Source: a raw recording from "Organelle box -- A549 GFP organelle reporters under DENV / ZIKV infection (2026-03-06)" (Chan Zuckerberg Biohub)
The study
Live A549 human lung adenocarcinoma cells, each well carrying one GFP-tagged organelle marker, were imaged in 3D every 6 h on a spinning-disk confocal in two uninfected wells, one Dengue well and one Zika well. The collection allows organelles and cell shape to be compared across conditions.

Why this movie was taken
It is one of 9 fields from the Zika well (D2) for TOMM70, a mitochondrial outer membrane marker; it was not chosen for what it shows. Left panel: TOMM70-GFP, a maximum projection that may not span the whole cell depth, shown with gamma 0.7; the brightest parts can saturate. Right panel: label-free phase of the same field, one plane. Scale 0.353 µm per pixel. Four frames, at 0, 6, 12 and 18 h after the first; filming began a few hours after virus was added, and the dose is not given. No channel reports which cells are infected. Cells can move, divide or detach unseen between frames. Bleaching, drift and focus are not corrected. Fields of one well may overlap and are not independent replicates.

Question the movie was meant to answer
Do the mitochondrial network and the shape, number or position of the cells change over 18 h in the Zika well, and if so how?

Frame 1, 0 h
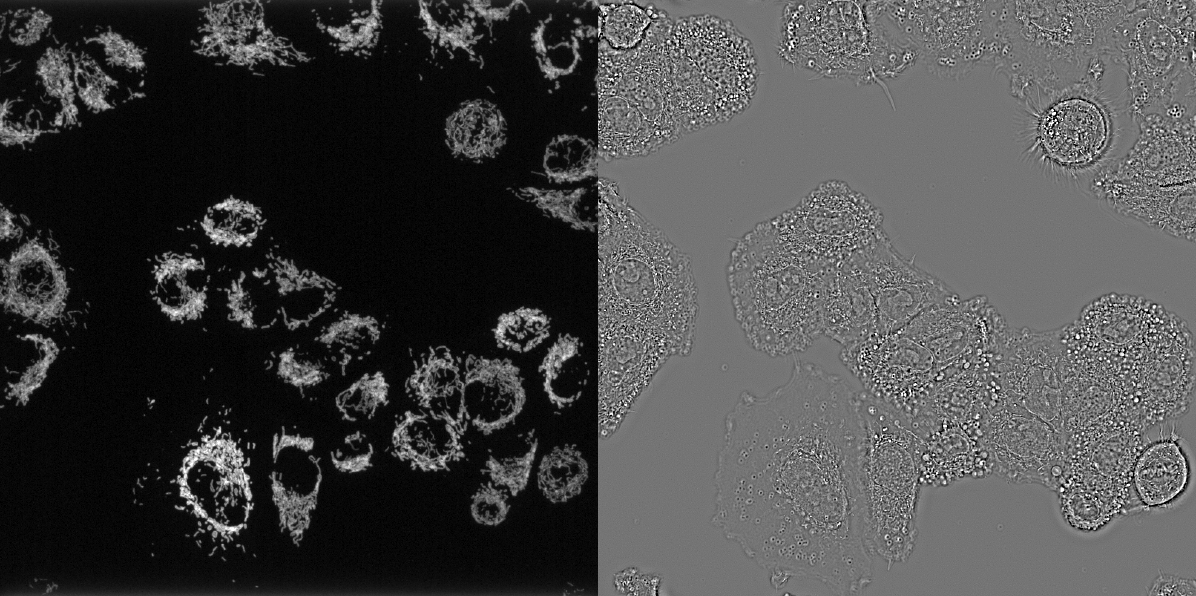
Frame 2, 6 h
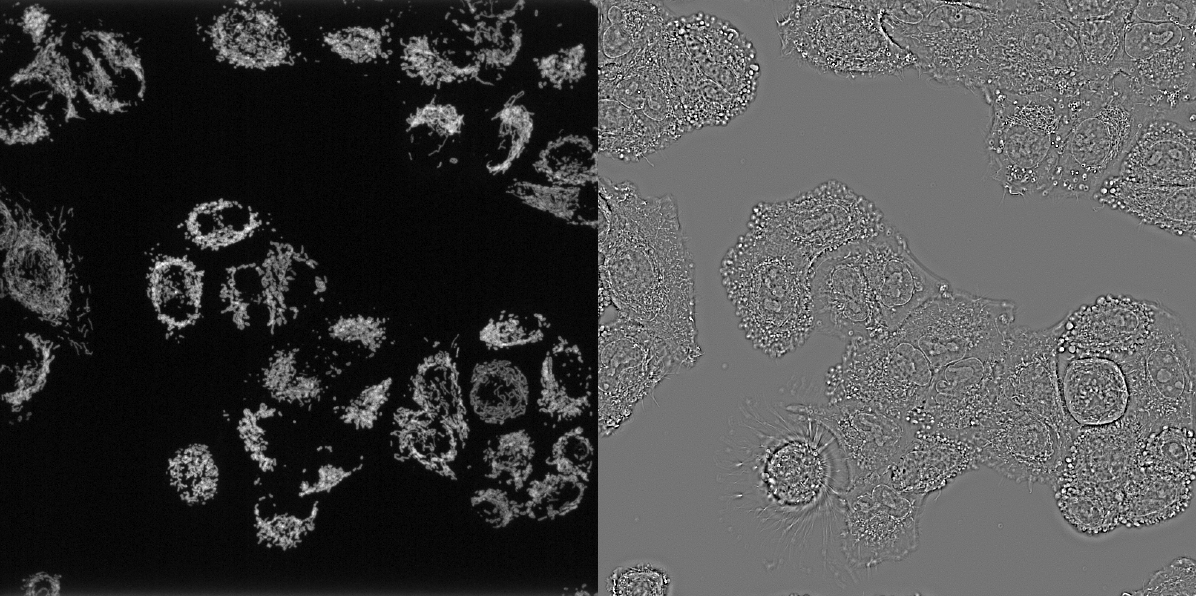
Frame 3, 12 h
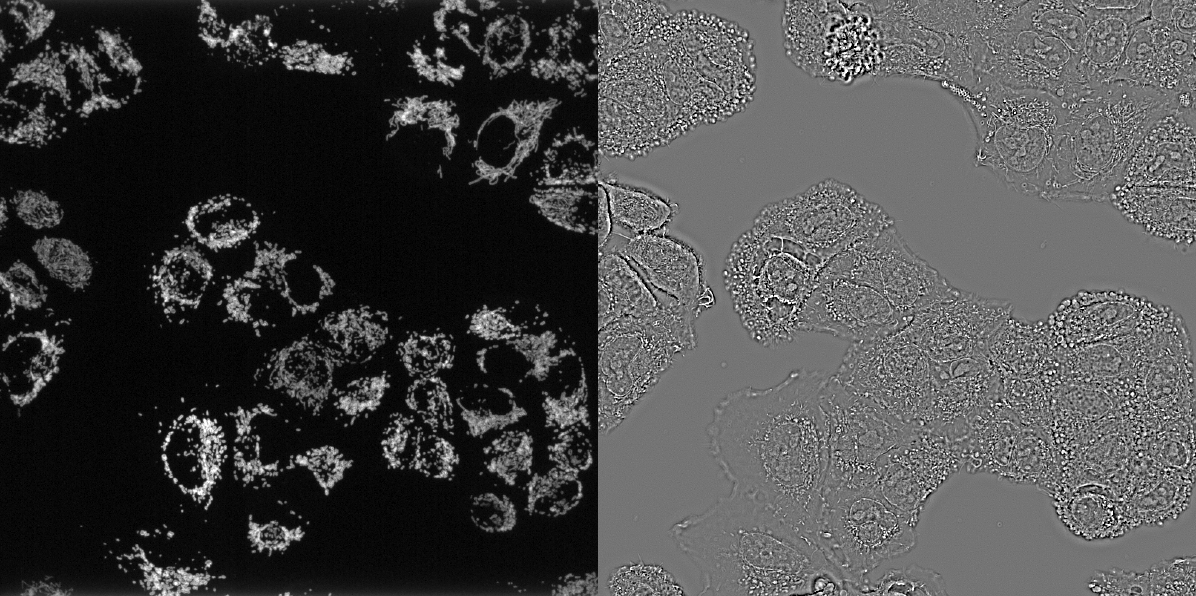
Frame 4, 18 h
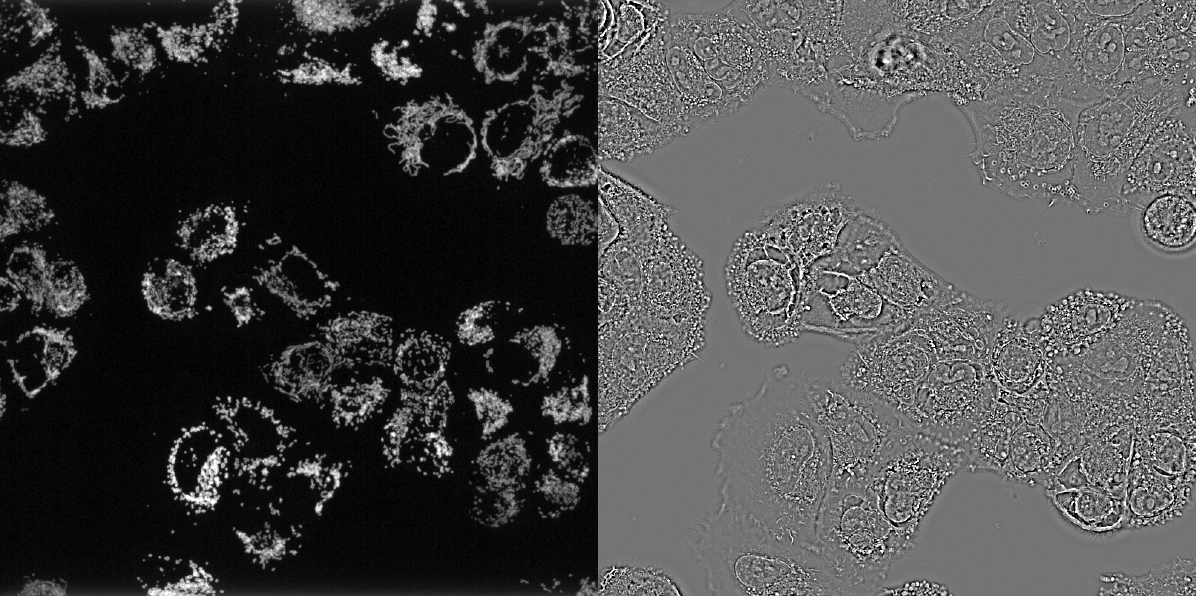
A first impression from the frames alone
Touching cells remodel their mitochondria in opposite directions. The two cells with the longest tubules at 6 h are replaced by about four clusters of short rods at 12 h, which persist at 18 h. Beside them, mitochondria that formed compact heaps at 0 and 6 h open into wider networks at 12 h. By 18 h one of these has fine, curved filaments running around its nucleus. A medium-wide stress or a focus shift should push neighbours the same way, so the change is probably set cell by cell. Infection state, cell cycle stage or recent spreading after an unseen division could set it. The notes describe only the fragmenting half.

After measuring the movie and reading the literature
One cell's mitochondria realign as neighbours' shorten
In one Zika-exposed field, two cells with long mitochondria gave way to about four with short rods, while one of three neighbouring cells regained aligned filaments; rods became commoner across all three fields viewed from that well, but which cells were infected is unknown.

The question was whether touching cells in one Zika-exposed A549 field remodel mitochondria in opposite directions. What decides the cause is missing: no infection label, no cell-cycle marker, no z-stack, and one Zika well.

Seen: two long-tubule cells at 6 h give way to about four clusters of rods by 12 h. Filament coherence drops from 0.468 to 0.382 to 0.332, and survives moving the box edges. Of three left neighbours, one, L2, realigns from 6 to 18 h (+0.134) and shows fine filaments round its nucleus. Two spread from 6 to 12 h, but L2's coherence hardly moves then. L1 is ambiguous: coherence and object length rise slightly while blobness also rises. L3 falls. Over the whole movie L2 has no clear net change (+0.024 [-0.016, 0.058]). The balanced split is therefore one group against one cell.

The other movies give the context. Tiles with low coherence rise in three of three Zika fields (0.13 to 0.36, 0.08 to 0.27, 0.09 to 0.29), and little or not at all in two uninfected fields (0.10 to 0.13, 0.08 to 0.09) and one Dengue field (0.19 to 0.11). The metric was chosen partly on one of these contrasts. In ZIKV_6, a group that becomes four cells shortens while the touching pair stays visibly tubular, though it also falls.

Division alone is unlikely to make lasting rods. In four of four dividing non-Zika groups measured, coherence did not fall, and a Dengue pair became four cells with long filaments. In ZIKV_8 tubules remained long after division and rods came later. These groups were picked by eye. The same control weakens the other half: uninfected cells that divide can gain 0.08 to 0.15, so L2's gain is not unusual in size.

Projection could contribute. An incomplete maximum projection can hide tubules in a heap or clip them in a taller cell, and neighbours of different height would respond differently. In-plane blur was tested; axial shift was not.

That neighbours differ is supported. That infection sets the difference is untested. The first reader's premise that a shared stress must move neighbours alike is too strong, since cells differ in timing and sensitivity.

Fragmentation graded by Zika protein is known in neural cells (PMC7785723), and fragmentation in RPE (PMC7381349) and trophoblast cells (PMC10539660). What remains is a live A549 example with one unexplained exception.

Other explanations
1. Division alone made the rods (about 0.1). Tested in 4 hand-picked dividing non-Zika groups (3 uninfected, 1 Dengue): coherence did not fall in any: 0.503 to 0.539 (Dengue, two to four cells), 0.351 to 0.452, 0.313 to 0.458, 0.368 to 0.450. Two of these begin as rounded cells, which lowers the start. Three of three dividing Zika groups measured end below their peak (R, ZIKV_6, ZIKV_8). Division of R itself was not seen.
2. L2 shows ordinary variation: spreading or cell-cycle stage (about 0.5 for L2). Rises of about 0.08 to 0.15 occur in uninfected cells that divide, so L2's +0.134 is not unusual in size; L2 itself did not visibly divide.
3. Projection depth (about 0.3 for L2; about 0.15 for the rods). A projection that misses part of a taller cell could hide tubules in a heap or cut them into short pieces, differently in neighbours. Not excluded.
4. Well, light or medium effect rather than virus (about 0.25 for the field trend). Not seen in the two other wells sampled (B2, C2); well A2 was not opened.
5. Cell replacement between frames (about 0.1).
6. Display, bleaching or in-plane blur (under 0.05): fixed contrast, little saturation, and blur keeps directions.

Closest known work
Nearest: PMC7785723 (opened). Zika fragments mitochondria into short rods and swollen puncta in neural stem cells and SNB-19 at 24 h; fragmentation correlates with viral protein, and MFN2 is lower in infected than uninfected cells. Same: rods, graded between cells. Differs: fixed neural cells with infection stained. Left as new here: only live A549 examples without an infection label, and one realigning neighbour. It also cites elongation in Zika-infected Huh7 (Chatel-Chaix 2016, not opened).
PMC7381349 (opened): about 54% of RPE cells fragmented after Zika, 48 h, fixed; also a mixed population.
PMC10539660 (opened): shorter, rounder mitochondria from 4 h in JEG-3; cites elongation in mesenchymal stem cells.
PMC12713146 (opened): live Zika infection, infected and bystander cells diverge in autophagy morphology; the passages read do not measure mitochondria.
PMC4441460 (opened): hyperfusion at G1-S, fragmentation from late G2 to mitotic exit.
PMC12474462 (abstract only): automated EM of Zika mitochondrial damage.

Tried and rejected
Connected-skeleton length and end density missed the visible R change and were dropped as evidence. Thresholded object length agrees for R and L2 but separates conditions weakly and gives mixed results for L1 and L3. Brightness as driver: tile correlations -0.25 to +0.02. Greater heterogeneity in Zika fields: tile SD does not rise. My earlier statements that L1 clearly shortens, that any focus shift is excluded, and that three other wells were sampled were too strong and are withdrawn. A balanced two-way split is not supported.

